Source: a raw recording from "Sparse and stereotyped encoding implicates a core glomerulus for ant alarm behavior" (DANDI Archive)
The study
The authors image odour-evoked calcium signals in the antennal lobe, the brain's first smell centre, of living clonal raider ants (Ooceraea biroi). They ask how alarm pheromones are represented across its glomeruli and how alike this is between individuals. Alarm pheromones, general odorants and a paraffin oil control were each given for 5 s.

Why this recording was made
It is one of many, from the general odorant set. A 60-day-old female worker (ObirOrco-QF2, 15xQUAS-GCaMP6s, ie1-DsRed) received 48% 3-hexanone from 2.3 to 7.3 s. GCaMP6s in olfactory sensory neuron axons brightens as calcium rises. Right antennal lobe; up is lateral, right is anterior, though the picture may be rotated or mirrored. Left panel: fluorescence, dim planes brightened. Right panel: largest dF/F among the planes against the first two volumes, black 0% or less, white +221%; falls are not shown, and movement or depth drift can cause speckle, patches or bright edges. Each frame is a maximum projection of 8 of 33 planes (35-140 µm deep, 15 µm apart), so depth is lost and structures can overlap. 40 frames, about 1.2 s apart, 0-47.18 s; 0.385 µm per pixel. Sideways movement was corrected; bleaching was not. Individual glomeruli are not labelled.

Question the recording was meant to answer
Does calcium in the antennal lobe change with 3-hexanone, and if so where, when and for how long?

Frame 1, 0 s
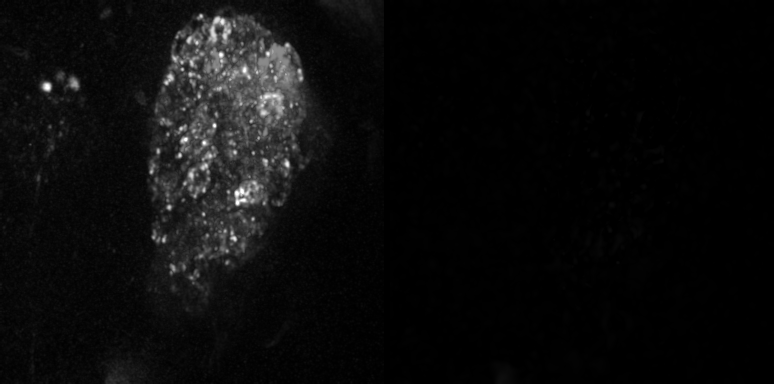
The olfactory sensory neurons of this ant are at rest, their axon terminals packed into the antennal lobe before any odour arrives. Each neuron in the antenna generally pairs the co-receptor Orco with one tuned odorant receptor. From other work, axons sharing a receptor converge on the same glomerulus, and clonal raider ants have around 500 glomeruli. There they pass signals to projection neurons and local interneurons. An odour that opens these receptor channels makes the neurons fire, and calcium enters their terminals through voltage-gated channels. GCaMP6s, driven by Orco, should report that presynaptic input, though its slow decay will outlast brief firing.

The resting lobe is already visible as an oval of dense puncta, probably axon terminals and varicosities, with several ring-like profiles suggesting terminals concentrated around glomerular rims. One glomerulus-sized patch near the presumed anterolateral edge is brighter and smoother. Such differences may reflect axon density, indicator level or resting calcium, so they are not evidence of activity.

The dF/F map is almost empty, as expected, because this volume is part of its own baseline. In about 2 s, 3-hexanone, a small ketone, will test which glomeruli hold responsive receptors: a few, or many.

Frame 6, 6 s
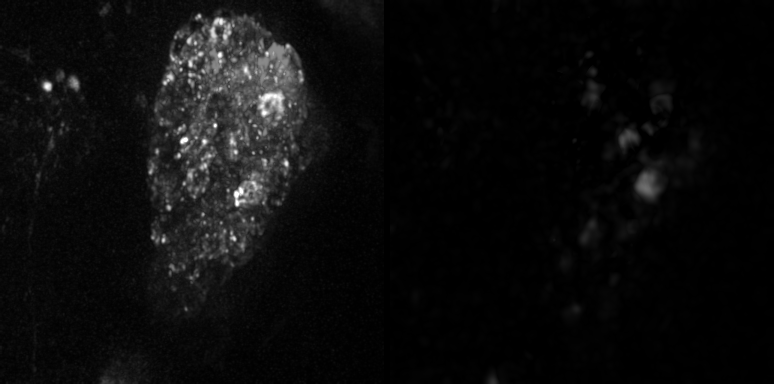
The olfactory sensory neurons have begun to respond to 3-hexanone: calcium is rising in the terminals of a small subset of glomeruli. The map stays nearly empty at odour onset and shows only unsettled speckle at about 4 s. By 5 s one compact, glomerulus-sized patch in the anterior half of the lobe clearly rises, and by 6 s it is stronger and joined by several weaker patches scattered along the lobe. The ring-shaped glomerulus near the anterior edge also brightens in the fluorescence itself, so its rise is not just a ratio artefact.

The delay of 1-2 s probably combines odour travel to the antenna with the slow GCaMP6s rise. The later patches may carry lower-affinity receptors, fewer responsive axons, or signals still climbing; inhibition from local interneurons could also restrain them. Most of the lobe, including the smooth bright patch, stays quiet, which supports treating its resting brightness as unrelated to odour activity. The spot beyond the lobe is probably drift.

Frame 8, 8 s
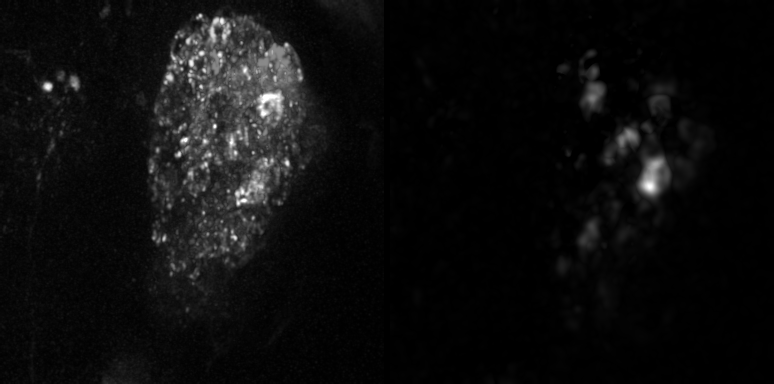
The olfactory sensory neurons are strengthening the same response rather than recruiting the whole lobe: calcium keeps climbing in the glomeruli already active at 6 s, including just after 3-hexanone delivery ends at 7.3 s. The leading glomerulus brightens steadily to near the top of the dF/F scale, and its signal extends laterally. Raw fluorescence also fills in beside its bright puncta. The extension could be the rest of its terminal field or a slower neighbouring glomerulus, which the projection cannot separate.

The lateral and central patches also rise, while the ring-shaped glomerulus and the more medial patch change less. These unequal gains probably reflect differing receptor sensitivity or axon recruitment, possibly shaped by presynaptic inhibition. The rise past odour offset may come from lingering odour, continued firing or slow GCaMP6s. Faint patches emerge near the anterior edge, but most of the lobe stays silent, so the response remains sparse.

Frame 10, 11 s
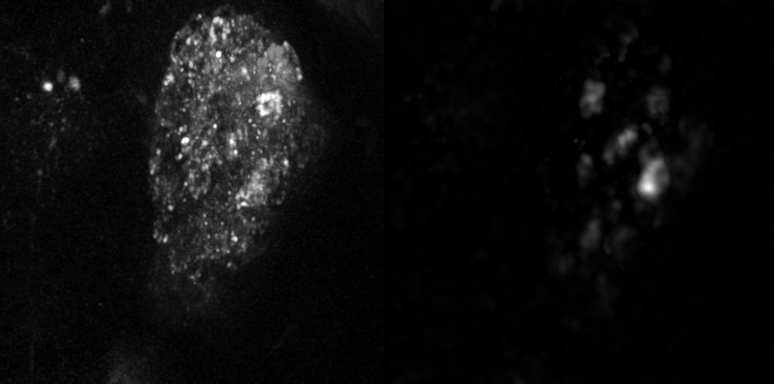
The olfactory sensory neurons are holding their calcium response about 4 s after 3-hexanone delivery ended, with only a modest decline starting in some glomeruli. The leading glomerulus stays near its peak and its dimmer lateral extension persists, while the lateral and central patches fade slightly. GCaMP6s decay alone would probably have lowered the signal more by now, so some axons may still be firing, driven by odour lingering around the antenna or by slow receptor shut-off. Saturation of the indicator at the brightest spot could also hide an early fall.

One more glomerulus-sized patch, posterior to the central one, strengthens through 10 and 11 s. It could be a late-responding glomerulus, perhaps one released from presynaptic inhibition, but a small depth shift could also bring it into view. The small spots lateral to the lateral patch largely disappear by 10 s, too abruptly to separate a brief response from movement. Most of the lobe remains quiet.

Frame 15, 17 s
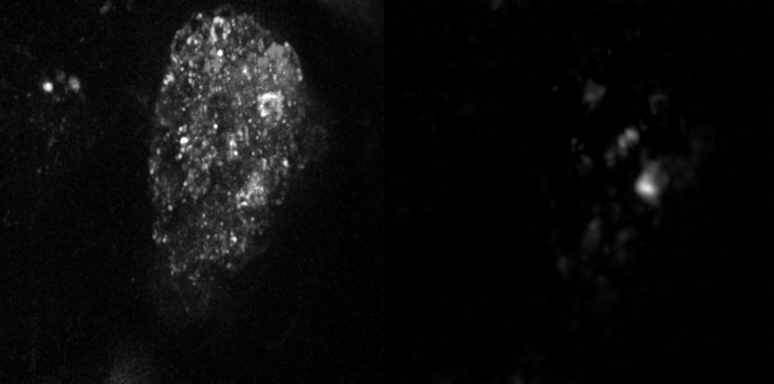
The olfactory sensory neurons are now slowly clearing calcium from their terminals, at different rates in different glomeruli. The leading glomerulus stays near its peak until about 12-13 s, then its core declines gently while its lateral extension fades to less than half. That mismatch favours two terminal populations, perhaps neighbouring glomeruli, though uneven recruitment within one remains possible. The lateral, medial and ring-shaped patches dim steadily, whereas the central patch holds up better.

Nearly 10 s after odour offset, the strongest signal is still well above baseline, longer than GCaMP6s decay alone would probably explain. Residual 3-hexanone at the antenna may still drive the most sensitive receptors, with slow calcium extrusion adding to the tail. Bleaching may contribute, but would not readily explain the unequal fading.

The posterior patch that grew by 11 s also declines gradually, to about half by 17 s, and raw fluorescence fades with it. That smooth course resembles the other weak responders, so a genuine late or slow calcium rise fits it better than brief movement, though a depth shift is not excluded. A separate pair of faint spots appears just lateral to it from about 11-13 s. They flicker around puncta that were already bright at rest, so they cannot yet be counted as a newly recruited glomerulus.

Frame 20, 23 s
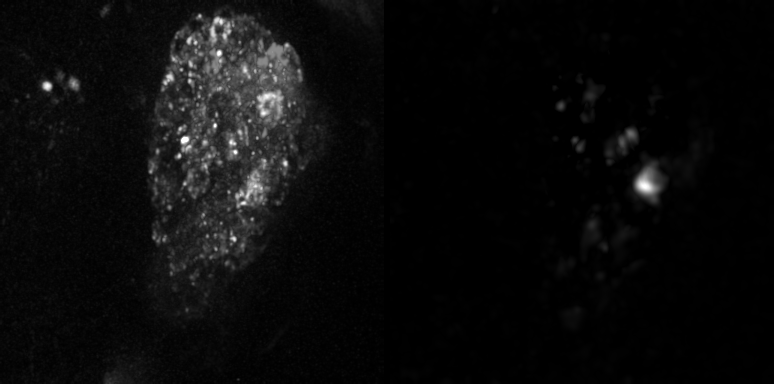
The olfactory sensory neurons of the leading glomerulus have stopped clearing calcium, while most of their weaker neighbours continue a slow return toward rest. The glomerulus's core holds and even brightens slightly from about 19 to 23 s, so the gentle decline noted at 17 s has not continued. Nearly 16 s after 3-hexanone ended, GCaMP6s decay alone is now an unlikely explanation. Renewed or continuing calcium entry is more plausible, probably because the most sensitive receptors still detect odour retained in the antenna or the air around it, or shut off slowly. A small depth shift could also supply the slight rise.

The lateral and ring-shaped patches dim further, and the central and medial ones fade more slowly, as expected if lower-affinity receptors lose their drive first. Several small spots around the lateral patch appear or sharpen abruptly at 23 s. With fine puncta at stake, movement is likelier than new recruitment. The response is therefore narrowing toward one dominant glomerulus.

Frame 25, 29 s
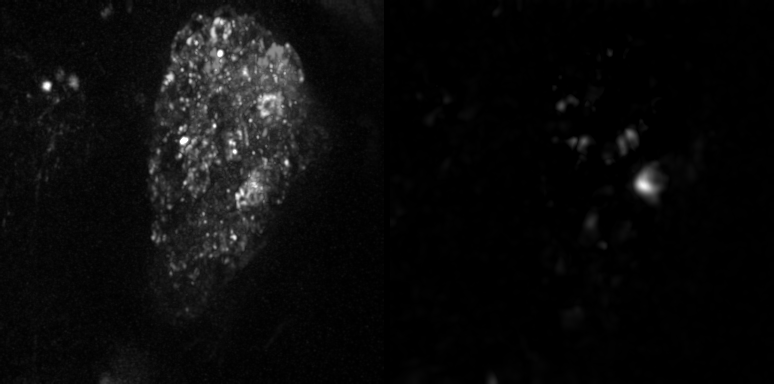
The olfactory sensory neurons feeding the leading glomerulus are keeping their calcium on a plateau nearly 22 s after 3-hexanone ended. The core dips around 25-27 s and recovers by 28-29 s, a wobble with no net trend, so the slight rise noted at 23 s was probably part of the same fluctuation rather than renewed drive. Sustained calcium entry still explains this better than GCaMP6s decay, but these frames cannot tell lingering odour from slow receptor shut-off.

The central patch also persists, while the lateral patch fades to almost nothing and its raw fluorescence slips slightly below the resting level. The ring-shaped glomerulus is back near baseline, and the medial patch is faint. Return of calcium to rest probably explains most of this, but bleaching or a depth offset must be adding to it, since the lobe as a whole is about a tenth dimmer than at the start.

The pair of small spots posterior to the central patch brightens two- to threefold from 23 to 29 s, in raw fluorescence as well. However, the puncta around them are changing pattern over the same seconds, and fine processes outside the lobe become clearer from about 25 s, so a depth shift is at least as likely as a late calcium rise. Most glomeruli remain quiet.

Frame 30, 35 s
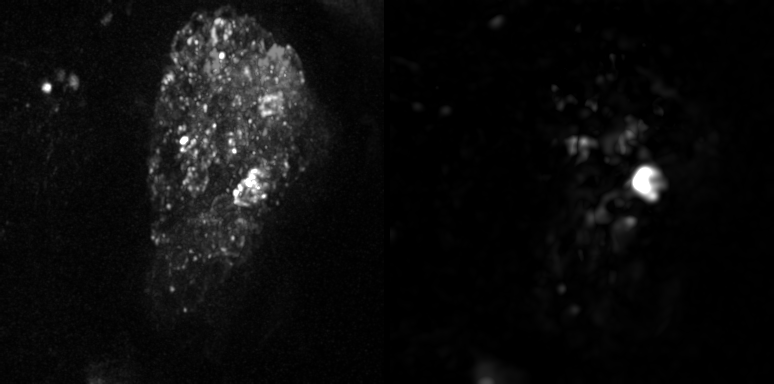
The olfactory sensory neuron terminals of the leading glomerulus appear to break from their plateau at 35 s, but a tissue shift makes this a doubtful calcium event. Its core dips at 30 s and recovers at 31 s, brightens modestly by 34 s, then jumps within one volume to the top of the dF/F scale, with its puncta brighter in raw fluorescence too.

Just medial to it, puncta fade and curved fibres come into view, clearest at 35 s, while dF/F fills with branching, fibre-like shapes. Calcium entry would not replace one set of structures with another, so the medial lobe has probably moved in depth, perhaps through muscle contraction or brain movement, bringing denser terminals into the sampled planes. A real burst of firing could coincide, but nothing here separates it from the shift.

The spots posterior to the central patch strengthen from 31 to 34 s, before the main shift. Fresh puncta appear among them and the surrounding pattern drifts further from its resting appearance, so a slow change in depth explains them at least as well as a late calcium rise. The lateral lobe keeps most of its structure and stays largely quiet.

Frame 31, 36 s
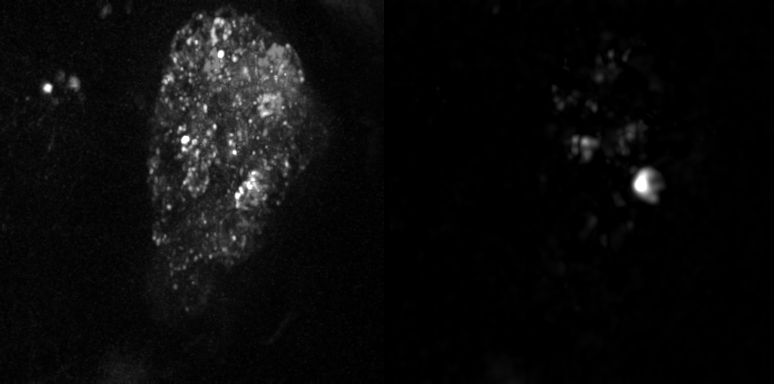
The olfactory sensory neuron terminals of the leading glomerulus fall back from the 35 s peak within one volume, so that jump was probably mostly tissue movement rather than a burst of firing. Raw fluorescence in the core returns to its 34 s level, and the saturated area shrinks to a small core on the posterior side. Meanwhile the branching, fibre-like dF/F signal just medial to it largely vanishes, and puncta replace the curved fibres in the medial lobe. The speed of the fall does not decide the matter, because sensors with kinetics like GCaMP6s can halve in about 0.6 s in mouse cortex (PMC4846379). The returning anatomy does, since calcium clearance would not bring it back. A small coincident calcium rise remains possible.

The core is still strongly above baseline almost 29 s after 3-hexanone ended, so the sustained signal outlasts the disturbance, although the lobe has not fully settled. The central patch rose and fell with the shift, so movement touched it too. The pair of spots posterior to it stays bright, but the puncta around it also keep their altered pattern. A lasting depth offset is therefore the likelier reason for its persistence, and a late calcium rise is only possible. Faint new spots near the lateral pole appear too abruptly to count as recruitment.

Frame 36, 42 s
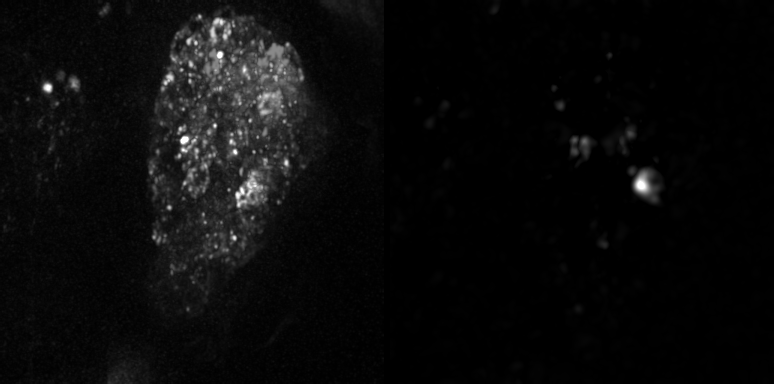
The olfactory sensory neuron terminals of the leading glomerulus are settling from their raised level after the tissue shift, and the fall is not yet clear evidence that calcium is clearing. The saturated core holds or grows slightly until 39 s, then shrinks unevenly, with a small rebound at 41 s, to its smallest by 42 s. That brings the core only back to about the level it had at 29-33 s, so it remains on its earlier plateau almost 35 s after odour ended. Weakening receptor drive as lingering 3-hexanone disperses could contribute, but so could tissue still returning toward its former depth.

The lateral patch, nearly gone before this interval, disappears, and raw fluorescence there and in the ring-shaped glomerulus now lies about a fifth and a sixth below the resting level. Clearing odour-evoked calcium cannot by itself take terminals below rest; bleaching, a depth offset or suppressed firing could. The central patch dims slightly, and the pair posterior to it fades unevenly by a quarter or more.

Fine processes outside the lobe sharpen again by 41-42 s, which favours a depth shift as one contributor. Faint curved signal medial to the leading glomerulus at 39 s vanishes by 40 s, together with a change in the puncta there, consistent with more movement. No new glomerulus clearly joins.

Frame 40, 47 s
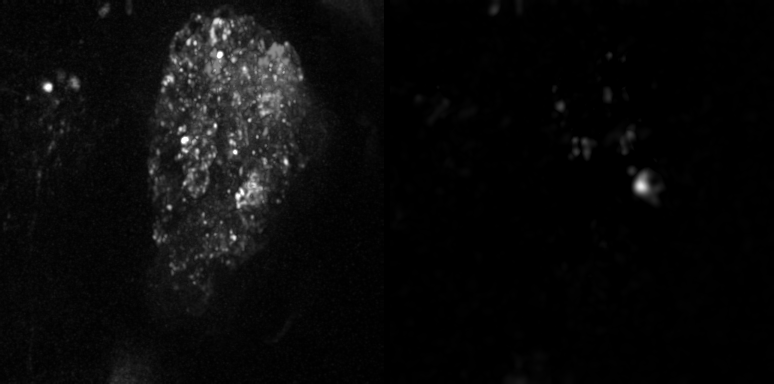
The leading glomerulus's olfactory sensory neurons still hold raised calcium when the recording ends, about 40 s after 3-hexanone stopped, though the signal is falling unevenly. Its core dims at 44-45 s, rebounds at 46 s and dims again at 47 s, ending about a quarter below its 42 s level and at its lowest since the odour was being delivered. That is the best sign yet of slow clearance, but the rebound is as large as the dips. Small depth shifts, with fine processes outside the lobe sharpening and fading, could produce it, and bleaching may add to the net loss.

The medial patch is essentially back at baseline. The central patch persists dimly, and the pair posterior to it loses about half its signal. A faint patch lateral to the central one is new from 44 s and strongest at 47 s, but it comes with the same depth changes and is not clear recruitment.

Overall, 3-hexanone drove a sparse response in this recording: one glomerulus rose strongly within 1-3 s and never recovered fully, a few others responded weakly, and most stayed quiet. Whether lingering odour or slow receptor shut-off sustained it remains unresolved.

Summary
Each olfactory sensory neuron in the ant's antenna generally pairs Orco with one tuned odorant receptor and sends its axon to a glomerulus. GCaMP6s there reports calcium entering the terminals, the input to projection neurons and local interneurons. The lobe was at rest at 0 s. After 3-hexanone began at 2.3 s, calcium rose by 5-6 s in one anterior glomerulus, then more weakly in lateral, central, medial and ring-shaped glomeruli. It climbed through 8 s, and the leading glomerulus stayed near its early peak until 12-13 s.

Most weaker responders then faded, the ring-shaped and lateral ones to about rest by 25-30 s, while the leading core dipped slightly, recovered by 23 s and held a plateau. Its jump at 35 s came with changed anatomy and mostly reversed at 36 s, so tissue movement is the likelier cause. By 42 s the core was back at its earlier plateau; it then fell unevenly but was still well above baseline at 47 s. Most glomeruli stayed quiet, so few receptor types in the imaged lobe appear strongly driven by this ketone in this ant. That is not general: recordings from two other ants show a much broader response, and related work also found 3-hexanone broad, declining with age (PMC11265976).

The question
Yes, calcium changes with 3-hexanone, in one strong and a few weaker glomerulus-sized regions. The movie answers whether and where clearly for the main response, but duration only partly. The 0 and 5-8 s frames show the onset, 8 s the broadest response, and 17-23 s the unequal decay. Weaker responses mostly fade over 10-30 s, while the leading one outlasts the recording. Its late size is uncertain because of movement, depth shifts, display saturation and a loss of about 16% in lobe fluorescence by the end. The dF/F map hides falls, so inhibition cannot be judged. The same ant's second 3-hexanone recording repeats the leading, lateral, central and medial responses. Its ethanol recording shows no matching early rise in the leading region, only late patches tied to movement. Together they support odour selectivity, although a paraffin oil control was not examined. Unlabelled, overlapping glomeruli cannot be named or counted exactly.

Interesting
1. The leading glomerulus holds calcium about 40 s after odour offset while its neighbours fade. Its receptors may detect lingering odour or shut off slowly. The second recording from this ant shows the same persistence, so I am confident of it, less of its late size, and unsure of the cause. Photoionisation measurements of the odour, antennal recordings and a clean-air flush could separate these explanations.

2. The lateral extension of the leading response peaks at about 8 s, halves by 17 s and is gone by about 31 s, while the core persists. The second recording repeats this, which favours two terminal populations, perhaps neighbouring glomeruli, over an accident of movement. Confidence is moderate, because the projection merges depths. Faster, finely spaced volumes with a calcium-independent axon marker would help.

3. A pair of spots posterior to the central patch grows from about 23 s, peaks at 34-36 s and loses over half its signal by 47 s. Slow recruitment or release from presynaptic inhibition is possible. A depth offset is likelier, because new puncta appear there and the second recording shows no sustained rise at that place. Repeated odour and control trials with a structural marker, then GABA receptor blockers, could test this.

